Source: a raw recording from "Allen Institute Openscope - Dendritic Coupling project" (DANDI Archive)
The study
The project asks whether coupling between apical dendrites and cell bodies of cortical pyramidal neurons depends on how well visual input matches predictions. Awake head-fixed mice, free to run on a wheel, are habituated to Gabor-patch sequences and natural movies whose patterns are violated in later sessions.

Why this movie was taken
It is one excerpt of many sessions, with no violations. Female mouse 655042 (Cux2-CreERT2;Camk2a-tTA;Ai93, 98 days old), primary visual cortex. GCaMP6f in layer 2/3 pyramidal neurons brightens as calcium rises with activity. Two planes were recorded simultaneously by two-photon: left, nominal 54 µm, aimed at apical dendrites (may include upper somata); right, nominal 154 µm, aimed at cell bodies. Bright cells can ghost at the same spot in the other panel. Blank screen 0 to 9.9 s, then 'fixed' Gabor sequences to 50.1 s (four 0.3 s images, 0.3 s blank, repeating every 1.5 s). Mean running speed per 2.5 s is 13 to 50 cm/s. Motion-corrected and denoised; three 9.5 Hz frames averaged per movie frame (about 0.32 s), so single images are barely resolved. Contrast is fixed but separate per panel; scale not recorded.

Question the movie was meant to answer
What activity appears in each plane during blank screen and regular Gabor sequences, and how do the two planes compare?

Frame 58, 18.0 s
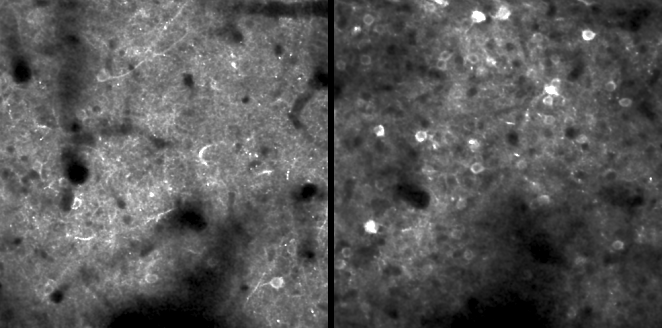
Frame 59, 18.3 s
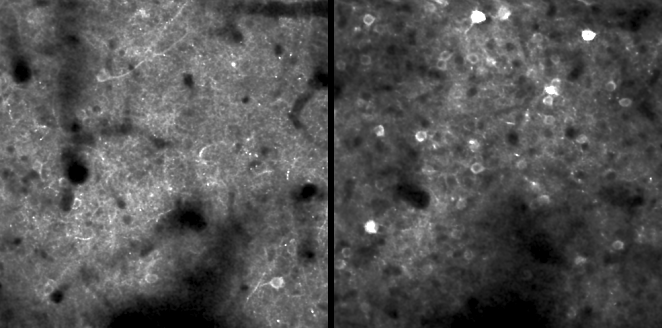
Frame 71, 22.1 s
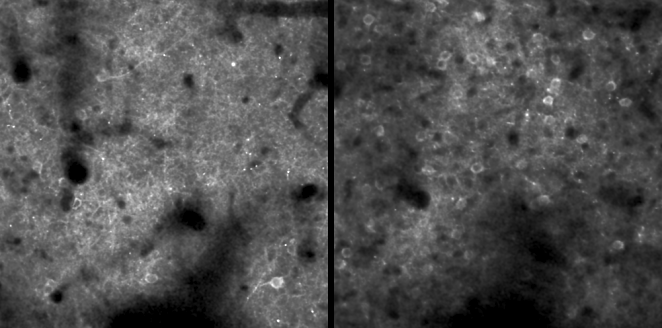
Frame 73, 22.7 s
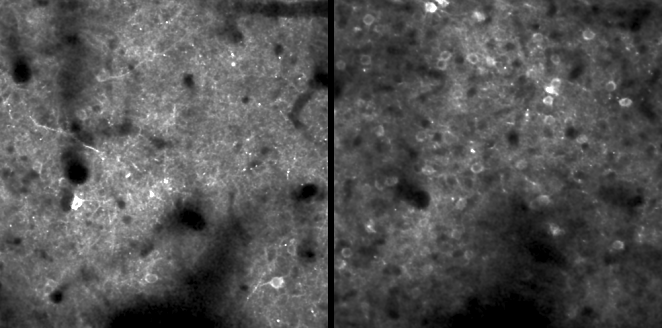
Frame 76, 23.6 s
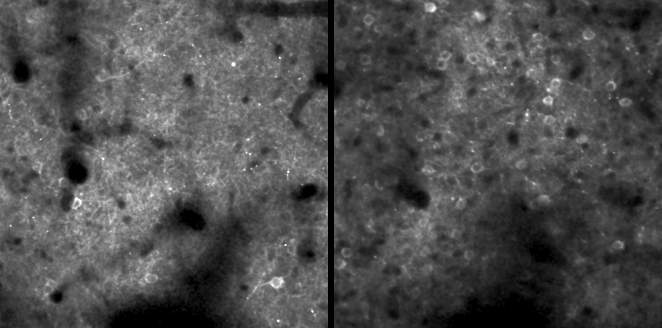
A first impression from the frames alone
The curved dendrite and one distant deep soma light together in all four dendritic events. Seen: the curved dendrite lights at 18.0, 32.8, 41.9 and 49.5 s, and the lower-left deep soma is bright or rising at each. The notes name it both 'left of the shadow' and 'lower-left', but it sits at the same place in the sheets. It also bursts without the dendrite, for example near 15.4, 29.9, 41.0, 45.4 and 48.5 s, most of these about 1.0 s into a sequence, whereas the joint events all start at 0.4 to 0.6 s. Inference: the two are more than half a field apart, so they are probably members of one recruited ensemble, not one cell. The dendrite may join only when the soma is recruited at the earlier phase. Small numbers, and the early phase is when many cells fire anyway.

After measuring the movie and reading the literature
Distant cell joins dendrite's events, but not uniquely
In one 50-second recording from a running mouse, a curved shallow dendrite brightened five times and a far-away deeper cell body was rising each time, but two other deep cells share four of those five events, so this looks like ordinary shared activity of a small group rather than a special pair.

A curved dendrite in the upper plane lights briefly during repeated Gabor sequences, and a deep cell body over half a field away rises each time. The pixels support this in 4 of 4 strong events (18.0, 32.8-33.1, 41.9, 49.5 s), far above noise. The agreement exceeds sequence-shifted data (r about 0.71 against at most 0.31), with no lateral frame shift.

Two details change. A fifth, weaker dendritic event occurs at 47.9 s, with the soma starting then but peaking later, so the 48.5 s soma burst is not cleanly solo. And one solo soma burst, at 29.9 s, is as early in the sequence as the joint ones.

The decisive tests of a special link cannot be run here: five events, 27 sequences, no matched population or amplitude, no anatomical tracing. What can be counted argues against a unique pair. (137,85) and (231,70) also rise in all four strong events. By early rises, (231,70) and (132,46) share four of the dendrite's five events, as this soma does. The soma is the best of 49 deep ROIs in only 19% of resamplings. Against that verdict, it keeps the highest point correlation and is the only ROI rising in all five events.

Population activity contributes: four of five dendritic events fall in the busiest third of sequences. It is not sufficient, since the overlap persists within population strata (p 0.009, uncorrected) and some busy sequences leave the dendrite dark. Fixed phase tuning of independent cells is also insufficient. A small co-recruited group fits best; its cause is untested. Distant full-overlap partners are common among shallow ROIs: 10 of 21 here and 9 of 15 in this mouse's other usable movie, but 3 of 20 and 0 of 5 in the two other mice.

Separate cells are inferred. Fragments sharing the dendrite's time course extend still farther from the soma, and the process between them has events the soma lacks. A single neuron whose weaker bursts do not reach the tuft, as in layer 5, is not excluded; joint bursts are indeed larger (p 0.016).

The phase idea, 4 of 5 early bursts against 0 of 7 late, is confounded by burst size, population and the dendrite's own early preference.

Three-frame averaging hides order below 0.3 s and may inflate synchrony; denoising could not be checked. The record does not report the pair and no paper on this dandiset was found. Coactive layer 2/3 ensembles in awake V1 are established: a correctly noticed but ordinary example.

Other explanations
1. Same neuron, with smaller or late somatic bursts failing to reach the tuft (about 12%). For: the soma rises in 5 of 5 dendritic events while 7 of 12 soma bursts lack the dendrite; joint bursts are larger (p 0.016); r = 0.75 lies within two clear shallow soma-process controls (0.70, 0.86; two other points gave 0.24 and 0.43). Against: 0.55 field apart; arbor fragments at (171,267) and (155,256), r 0.95 and 0.94 with the dendrite, lie still farther away; the process lying between, at (239,85), has events the soma lacks (f87, f119) and r 0.41; at 47.9 s the dendrite is steepest 2 frames earlier; a 328-unit soma burst (15.4 s) leaves the dendrite dark while 285 (41.9 s) does not.

2. Phase gating: the dendrite joins only when the soma fires early (about 5%). For: 4 of 5 early versus 0 of 7 late. Against: the 29.9 s early burst has no dendritic event; 5 of 5 dendritic events are early anyway; soma amplitude and population size differ between the groups. The early/late test with both matched could not be run (n = 12 bursts, largest late burst 328, only one late burst above 275).

3. Fixed, independent phase tuning alone (<5%): rejected as sufficient, because overlap across sequences exceeds the phase-held null (p 0.0014). Shared trial-to-trial variation is needed.

4. Artefact of motion, crosstalk, denoising, averaging or excerpting (<5% for the events themselves). A faint ghost of the soma sits in the shallow panel at its own position (224,34), r 0.70, far from the dendrite. Three-frame averaging (0.3 s) hides order within a frame and inflates apparent synchrony and lag 0. The authors' denoising cannot be checked without raw frames and might smear time, but would not be expected to link sites half a field apart. The 50 s excerpt limits the count to 5 events. Axial motion was not measured.

5. Running: 37-44 cm/s at dendritic events, 29-50 at solo bursts, mean 37, 2.5 s bins; too coarse to decide.

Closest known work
PMC8376248 (Perez-Ortega 2021; opened, passages read), the nearest. Same: coactive L2/3 pyramidal ensembles in awake mouse V1, evoked and spontaneous. Differs: somata only, drifting gratings, many repeats. Left as new here: only that one shallow dendrite's events are shared with three distant deep ROIs, a single example.

PMC6974354 (Francioni 2019; opened, passages read). Same: nearly all tuft events seen in the soma, about 40% of somatic events absent from the tuft, and coupling unaffected by stimulation or running. Differs: L5, identified single neurons; here L2/3 and identity unproven.

PMC10192216 and PMC10860604 (opened, passages read): same consortium and Gabor sequences; one plane per animal, no cross-plane pairs.

PMC13171287 (abstract only): population-coupled 'choristers' and 'soloists' in macaque V1/V4 spiking.

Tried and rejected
- Unique pairing: not supported by ROI ranking, leave-one-event-out (soma ranked clearly first only when the last event is dropped, tied when the second is dropped) or sequence bootstrap. It does keep the top point estimate and is the only ROI rising in all five events.
- Population size alone: insufficient.
- Independent phase tuning alone: insufficient; my first draft said it was enough.
- Lateral motion: rejected; axial motion not measured.
- Tracing to a parent soma: same-cell dendrite fragments are found at 0.94-0.97, and no deep soma exceeds 0.71 in the ROI ranking; the parent is unresolved or outside both planes.
- Matched amplitude/population test of phase gating: not possible with 12 bursts.
- Longitudinal repeat in the same mouse: planes do not match.
- First cross-movie script failed on a syntax error, rerun as a check.

